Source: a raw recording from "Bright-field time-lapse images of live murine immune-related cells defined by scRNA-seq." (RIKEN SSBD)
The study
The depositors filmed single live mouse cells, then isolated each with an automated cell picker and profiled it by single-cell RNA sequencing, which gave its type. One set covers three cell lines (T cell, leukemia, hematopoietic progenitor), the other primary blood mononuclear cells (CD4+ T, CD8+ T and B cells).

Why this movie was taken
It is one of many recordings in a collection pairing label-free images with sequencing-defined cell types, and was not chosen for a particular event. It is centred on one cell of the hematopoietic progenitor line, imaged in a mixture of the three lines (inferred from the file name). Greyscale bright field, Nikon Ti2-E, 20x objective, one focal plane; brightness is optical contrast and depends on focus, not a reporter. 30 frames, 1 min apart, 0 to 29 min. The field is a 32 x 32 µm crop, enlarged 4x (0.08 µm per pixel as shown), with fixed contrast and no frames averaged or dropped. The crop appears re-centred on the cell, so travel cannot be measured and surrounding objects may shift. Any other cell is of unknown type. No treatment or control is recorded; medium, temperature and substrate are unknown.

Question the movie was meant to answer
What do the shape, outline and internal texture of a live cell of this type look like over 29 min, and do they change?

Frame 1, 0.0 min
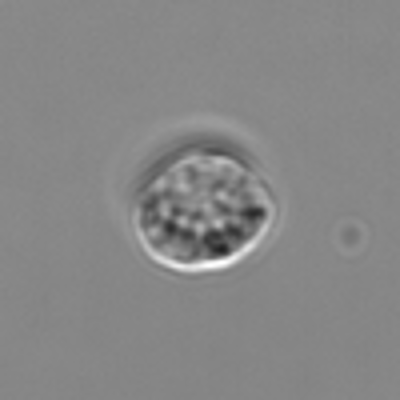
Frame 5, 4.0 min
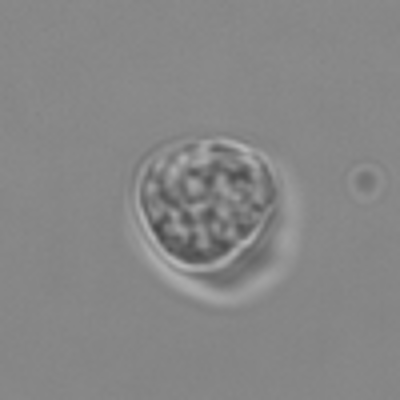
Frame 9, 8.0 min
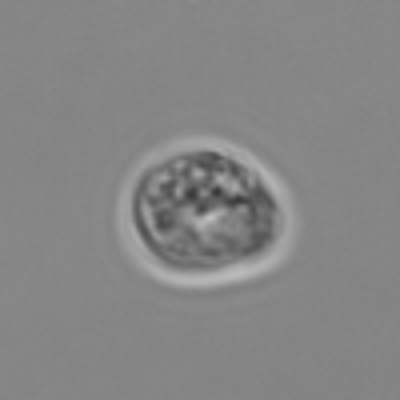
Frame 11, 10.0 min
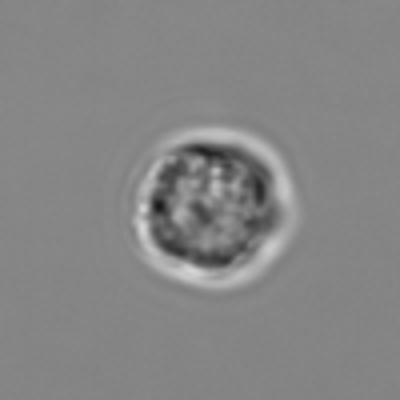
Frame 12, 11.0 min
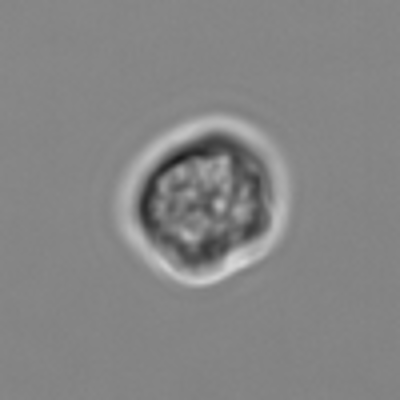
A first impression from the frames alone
The cell may travel several µm per minute toward its smooth, organelle-poor side. Seen: the particle stays within about 1 µm per minute of the same position relative to the cell from 0 to 3 min. It then shifts by roughly 2.5, 9, 6.5 and 3.5 µm in successive minutes (by eye, about ±0.5 µm), always broadly the same way, and is out of the crop by 8 min. Re-centring the crop on a stationary cell could not produce this, because the outline itself changes by only 1 to 2 µm. If the particle is stuck to the substrate, the cell moves in the direction its blurred crescent points at 4 and 5 min, and toward the side that is smooth at 8 and 9 min. Inference: the crescent may be a leading lobe or lean of a briefly moving cell rather than a random tilt, and re-centring would have hidden the travel. This goes beyond the notes, which treat the cell as never crawling. Alternatives are a loose particle drifting or diffusing, or flow pushing or rolling a non-adherent cell. The near-stillness before 3 min argues mildly against a freely diffusing small particle.

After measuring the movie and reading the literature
The cell really travels, but perhaps only drifts
Faint fixed background texture shows that this one round blood-progenitor cell moved about 105 µm in 29 minutes while a nearby speck of debris stayed almost still, but whether it crawled or was pushed was not tested, and a shared heading in three of four travelling cells makes a push more likely.

Stated first: the tests that would settle the cause could not be run. They are the uncropped field, the motion of loose bystanders, a flow or tilt control, and faster sampling to see rolling. The test of a leading smooth lobe came out null and was weak. What stands is that this one cell travelled; why it travelled is inference.

SEEN. The empty background carries a faint texture that shifts with the crop, giving a reference the first reader did not have. 28 of 29 steps match better than any pairing with unrelated movies by peak ratio. From 4 to 7 min the particle and background shift together within about 0.3 µm in 3 of 3 steps, so the particle was still and the cell moved. The particle hopped about 1.7 µm once, with a changed image, so it was not perfectly fixed, but it belongs to the sample. In plate8_43, debris and a neighbouring cell also hold position while the filmed cell leaves.

The cell is nearly still until 3 min, moves 20 µm net from 4 to 8 min, and continues with a pause at 14-19 min to 105 µm net, reaching 10 µm/min. Travel appears in 4 of 6 movies, counting this one; 2 of 6 show almost none.

Could processing make this? The images are one focal plane without averaging. Re-centring hides travel rather than creating it; centroid wander is corrected. Enlargement cannot shift debris by 17 µm.

CRAWLING OR CARRIED? The crescent points along the motion at 4, 5, 8 and 9 min, but similar crescents appear when the cell is still, and smoothness does not predict heading. The same test does not clearly recover polarity in a visibly polarised leukemia cell, so polarity is not excluded.

Fast steps point to 53° here, 54° in plate8_43 and 52° in plate5_52: 3 of 4 travelling cells, on different plates. Chance is about 0.0009, computed after seeing the data with a chosen window. A fixed push on weakly attached cells would explain this. Against it: the leukemia cell heads to -15°; the first 25 steps of plate5_52 head to about 3°; a neighbour and a plate7_30 progenitor stay still. I put passive carriage at 60%, active travel without a shared cue at 27%, with one at 8%.

The record does not report travel and no source paper was found. The nearest opened paper, PMC6706139, already describes suspension cells floating during imaging; progenitor motility is also known. What remains is practical: travel can be recovered from these crops, and shape changes may partly reflect transport. The deciding test is whether loose cells in the uncropped field all move to the lower right together.

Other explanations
1. Active amoeboid or bleb-like travel, about 27%. For: speed of a few to 10 µm/min with pauses, changing outline, crescent ahead at 4, 5, 8 and 9 min, still neighbour in plate8_43. Against: shared heading in 3 of 4 travellers; no stable front or rear seen; crescent test null. That test is weak: in the visibly polarised leukemia cell it gave cos 0.33, with 12% of nulls as high, so it cannot exclude polarity.

2. Active cells following a shared cue, about 8%. Explains the shared heading; no gradient is recorded and the leukemia cell differs. Untested.

3. Stage drift or re-centring error, under 3%. Particle, debris, neighbour and background agree while the cell moves; two movies have almost no net motion.

4. Loose particle passing a still cell, under 3%. Background gives the same shifts in 3 of 3 steps. A single 1.7 µm hop shows the particle was not perfectly fixed, but is far smaller than the 17 µm shift from 4 to 7 min.

5. Rolling is a sub-case of passive carriage, not resolved: texture correlation 0.32 moving and 0.32 still here; 0.27 and 0.38 in plate8_43.

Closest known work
Nearest: PMC6706139 (opened, passages): suspension cells (Jurkat) float freely in an uncovered dish and leave the field. Same: blood-type cells displaced during filming. Differs: no speeds or directions in the passages read; agarose is used to stop it. Left as new: only the measurement that travel in these re-centred crops can be recovered from background texture, and the shared heading in 3 of 4 travelling cells.

PMC9519589 (opened, passages): velocity and directionality of human megakaryocyte-erythroid progenitors. Differs: collagen-based semisolid medium, 10 min intervals, no crescent.

PMC4649139 (opened, passages): human and mouse stem/progenitor cells move in bone marrow. Differs: in vivo.

PMC11355451 (opened, passages): fiducial-free frame alignment sensitive to fine background features. Differs: full fields, stage drift.

PMC11520405 (abstract only): immune cells migrate at over 10 µm/min, so the speed itself is ordinary.

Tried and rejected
First automatic particle detection picked cell-edge pixels in frames 0, 3, 8 and 9; replaced by seeded fits. Single dark points at 12, 19, 22 and 24 min occur in isolated frames and were not used as position markers. Matching background mosaics between movies gave no convincing match, so whether the pattern is on the camera or the substrate is undecided; particle and debris agree with it either way. First smoothness measure failed its positive control, giving a negative cosine in the polarised leukemia cell (-0.30, -0.46), and rim roughness gave no link in this movie (0.18, below most nulls). The polar measure also gave no link: 0.16 here, -0.02, -0.08 and -0.25 in the other progenitors, 0.33 in leukemia. Halo brightness rose from 27 at 4 min to 112 at 29 min, but its correlation with speed was weak (rho 0.31, p 0.10), so lift-off is not claimed. The neighbour circle fit failed in plate8_43 frame 3, mostly outside the crop.

